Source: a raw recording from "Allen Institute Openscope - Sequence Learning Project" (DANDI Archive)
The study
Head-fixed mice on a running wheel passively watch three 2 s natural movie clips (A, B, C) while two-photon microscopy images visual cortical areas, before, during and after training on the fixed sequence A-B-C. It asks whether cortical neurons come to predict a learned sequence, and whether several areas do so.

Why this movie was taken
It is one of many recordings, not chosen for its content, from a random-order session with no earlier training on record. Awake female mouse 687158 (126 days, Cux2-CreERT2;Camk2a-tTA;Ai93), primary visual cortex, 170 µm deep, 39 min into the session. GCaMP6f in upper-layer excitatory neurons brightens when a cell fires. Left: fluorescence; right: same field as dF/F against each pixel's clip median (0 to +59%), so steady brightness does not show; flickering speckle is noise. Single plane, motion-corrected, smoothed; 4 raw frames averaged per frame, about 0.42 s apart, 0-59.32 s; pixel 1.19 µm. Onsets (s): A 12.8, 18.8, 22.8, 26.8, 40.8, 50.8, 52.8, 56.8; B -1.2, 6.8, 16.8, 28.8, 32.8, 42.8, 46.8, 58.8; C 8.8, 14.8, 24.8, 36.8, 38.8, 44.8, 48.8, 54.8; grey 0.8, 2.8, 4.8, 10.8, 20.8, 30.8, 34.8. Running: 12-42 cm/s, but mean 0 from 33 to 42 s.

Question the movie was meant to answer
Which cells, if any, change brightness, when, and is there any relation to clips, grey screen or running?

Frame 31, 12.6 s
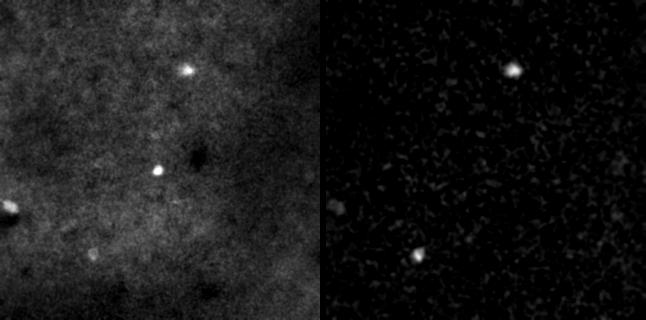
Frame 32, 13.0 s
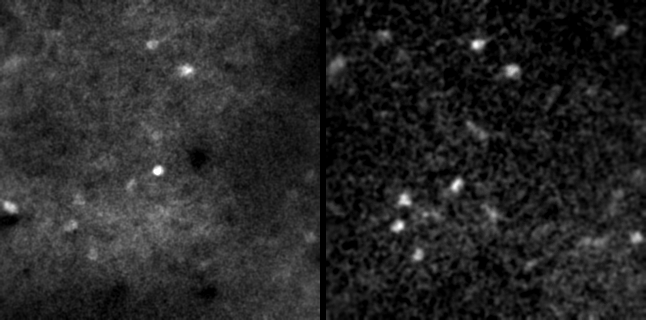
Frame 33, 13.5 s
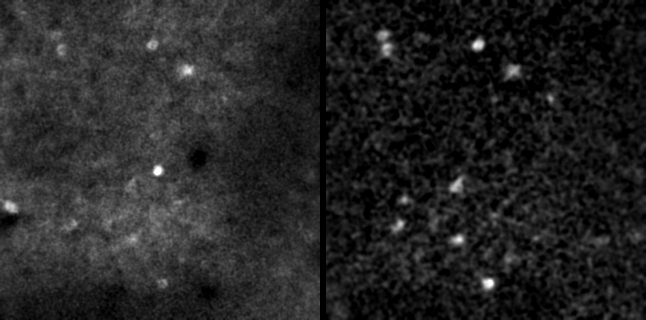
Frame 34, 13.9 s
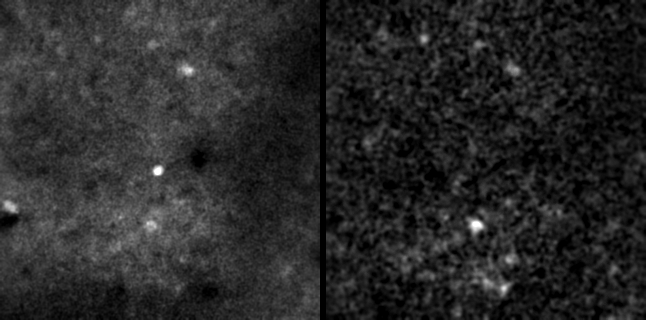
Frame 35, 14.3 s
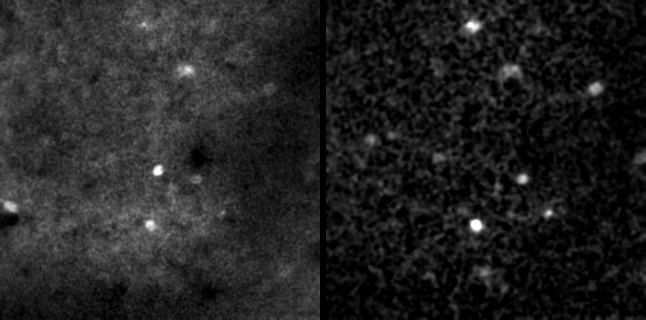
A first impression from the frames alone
The grey-responsive neuron fires only after longer runs of movie, as a rebound from adaptation would. Seen: this soma bursts after clips give way to grey at about 11.4, 21.5 and 31.6 s and fails at 34.8 s. From the schedule, those greys followed 4, 8 and 8 s of unbroken movie, whereas the failed one followed a single 2 s clip. The 11.8 s burst looks weaker than the later two, although the display clips. The three successes followed C, A and B in turn, so no single clip drives it. Inference: the cell may be released from inhibition or adaptation that builds up with contrast exposure. The notes had only stillness to explain the last failure. The grey at 0.8 s also failed, but the earlier history is unknown apart from B. Stillness, or recent firing about 3 s earlier, remain rivals.

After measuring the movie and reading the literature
Visual neuron fires when movie turns grey
One mouse visual-cortex neuron fired at three of five switches from movie to blank screen and at none of 22 movie clips; the idea that it needs a longer stretch of movie first rests on one clear failure, while the mouse stood still, and four similar cells in other recordings show no such rule.

The test that would settle this finding, the cell's whole-session trace with running matched, cannot be run here. What follows rests on 59 s and five switches to grey, one with unknown history.

A soma in the lower left of this V1 field fires three times, each just after a clip gives way to grey: +0.91, at least +1.36 and +1.09 at 11.4, 21.5 and 32.0 s. It responds at 3 of 5 clip-to-grey switches and 0 of 22 clips. The image is stable, including around the silent grey at 34.8 s. The reader's description is right, including runs of 4, 8 and 8 s for successes and 2 s for the failure.

That the cell answers the end of the clip is well supported. A strict rule finds 2 such cells of 87, against 0.05 expected by shuffling (p = 0.003), though I set the rule after seeing the cell. Two days later, in the same field with clips but no grey, the matching spot was nearly silent.

That it needs a longer run of movie is not supported. One failure has known history; the three longest of four runs succeed by chance one time in four. Run length also equals time since the last grey, and the mouse stood still at the failure.

Other recordings show no general rule. In four grey-switch cells from three movies, responses passed threshold at 9 of 14 switches after 2 s and 7 of 15 after longer runs; mean size after 2 s was equal or larger in all four. In the main movie a second cell gave only 0.08 after 8 s. None is the same cell, so this speaks to generality only. Taken alone, the two V1 cells do correlate with run length (rho 0.95), but only by treating 0.8 s as a 2 s run and by including the still trial.

Stillness is a plausible but unproven contributor. The strongest B cell fell to 0.24 as the mouse stopped, against 0.56-1.12 otherwise, and locomotion is known to raise layer 2/3 activity on grey screens. Against it, as many cells answered clips in stillness (mean 7.0) as otherwise (7.06); a cross-validated test was not significant (p = 0.15); and this cell also missed at 0.8 s while the mouse ran. I therefore favour an unreliable offset cell, with or without a state effect. Mechanism is untested.

Offset responses are long known; the nearest opened paper reports duration-gated ones in mouse auditory cortex. No source paper was found. Nothing new is established.

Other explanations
1. Run-length adaptation or release from inhibition (about 12%). For: successes after 4, 8, 8 s (3 of 3) and failures after 2 s (1, or 2 if 0.8 s counts); peaks 0.91, >=1.36, 1.09. Against: the three longest of four succeed by chance 1 in 4 times (1 in 10 for five); fully confounded with stillness at the failure. In four strict grey-switch cells of three other movies, threshold responses came at 9 of 14 switches after 2 s and 7 of 15 after longer runs, and mean size after 2 s was equal or larger in all 4 (0.27 vs 0.25, 0.35 vs 0.17, 0.17 vs 0.17, 0.37 vs 0.15). The second V1 cell gave only 0.08 after 8 s, but 0.56 at 0.8 s (run at least 2 s). LM counts of rising cells: mean 4.25 after 2 s, 4.0 after 6-12 s. These are other cells and mostly other areas, so they test generality only.
2. Refractoriness or short recovery since the last grey (about 10%). In this schedule time since the last grey equals run length, so it cannot be separated from 1. The trace was back at baseline before 34.8 s.
3. A specific preceding clip (about 5%). C, A and B each preceded a success; both misses followed B, and so did one success.
4. Chance coincidence with grey (about 3%). Three events all in switch slots: 10/4495 for one cell, chosen among 87. A loose criterion gave no excess (2 vs 2.25, p = 0.62); the strict one did (p = 0.003), but it was set after seeing the cell.
5. Drift, focus or bleed-through (under 3%).
Rivals 1-3 explain the miss and share the remaining 35% with unlisted causes; 4-5 dispute the response itself.

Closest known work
Nearest: PMC5043382 (opened): mouse auditory cortex off-responses after 7 s but not 1 s tones, attributed to disinhibition; it also cites visual offset responses as known. Same: offset response gated by duration over seconds. Differs: auditory, tones, mainly wide-field imaging; here duration is not separable from stillness.
PMC2441438 (opened in part): ferret areas 17/18, OFF response shrinks with stimuli below 100 ms.
PMC4537103 (opened in part): mouse V1 late rebound favours shorter flashes and is absent above 200 ms; it distinguishes this from the well-known OFF response.
PMC5030095 (opened in part): layer 2/3 excitatory cells more active in locomotion, also on grey screen (median index 0.17 grey, 0.19 gratings); no offset analysis in passages read.
PMC3661981 (opened in part): locomotion raises V1 spontaneous and peak rates.
PMC12369306 and PMC8397750: abstracts only; optogenetic rebound, and unstable gain of V1 movie responses.
Left as new: nothing established; only the untested idea of a seconds-long charge-up in V1 offset cells.

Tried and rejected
Drift, focus, spliced frames: none. Display: saturation in frames 52-53, slightly frame 77, so peak order is only partly reliable. Averaging: 0.42 s frames and smoothing could hide a very small response at 34.8 s, but not one like the other three, each lasting several frames; the averaging cannot create three isolated bursts of 0.9 or more. The median-based dF/F panel was not used. The 59 s excerpt can, and probably does, make a run-length pattern out of four or five switches.
Against my reading: the two-cell V1 correlation with run length (rho 0.95, p = 0.014), which counts 0.8 s as 2 s and has its low point in stillness; no population drop in stillness; cross-validated stillness test not significant; loose count of grey-switch cells not above shuffle in V1, LM and the first PM movie; strict count not significant in the second PM movie (p = 0.089).
Correction: the PM cell in rec_16015534 rose at all eight switches (0.15-0.33) but passed the noise threshold at only 4 of 8.
Grey-after-grey in LM: 0-1 of 116 cells rise, against 2-8 at clip-to-grey.

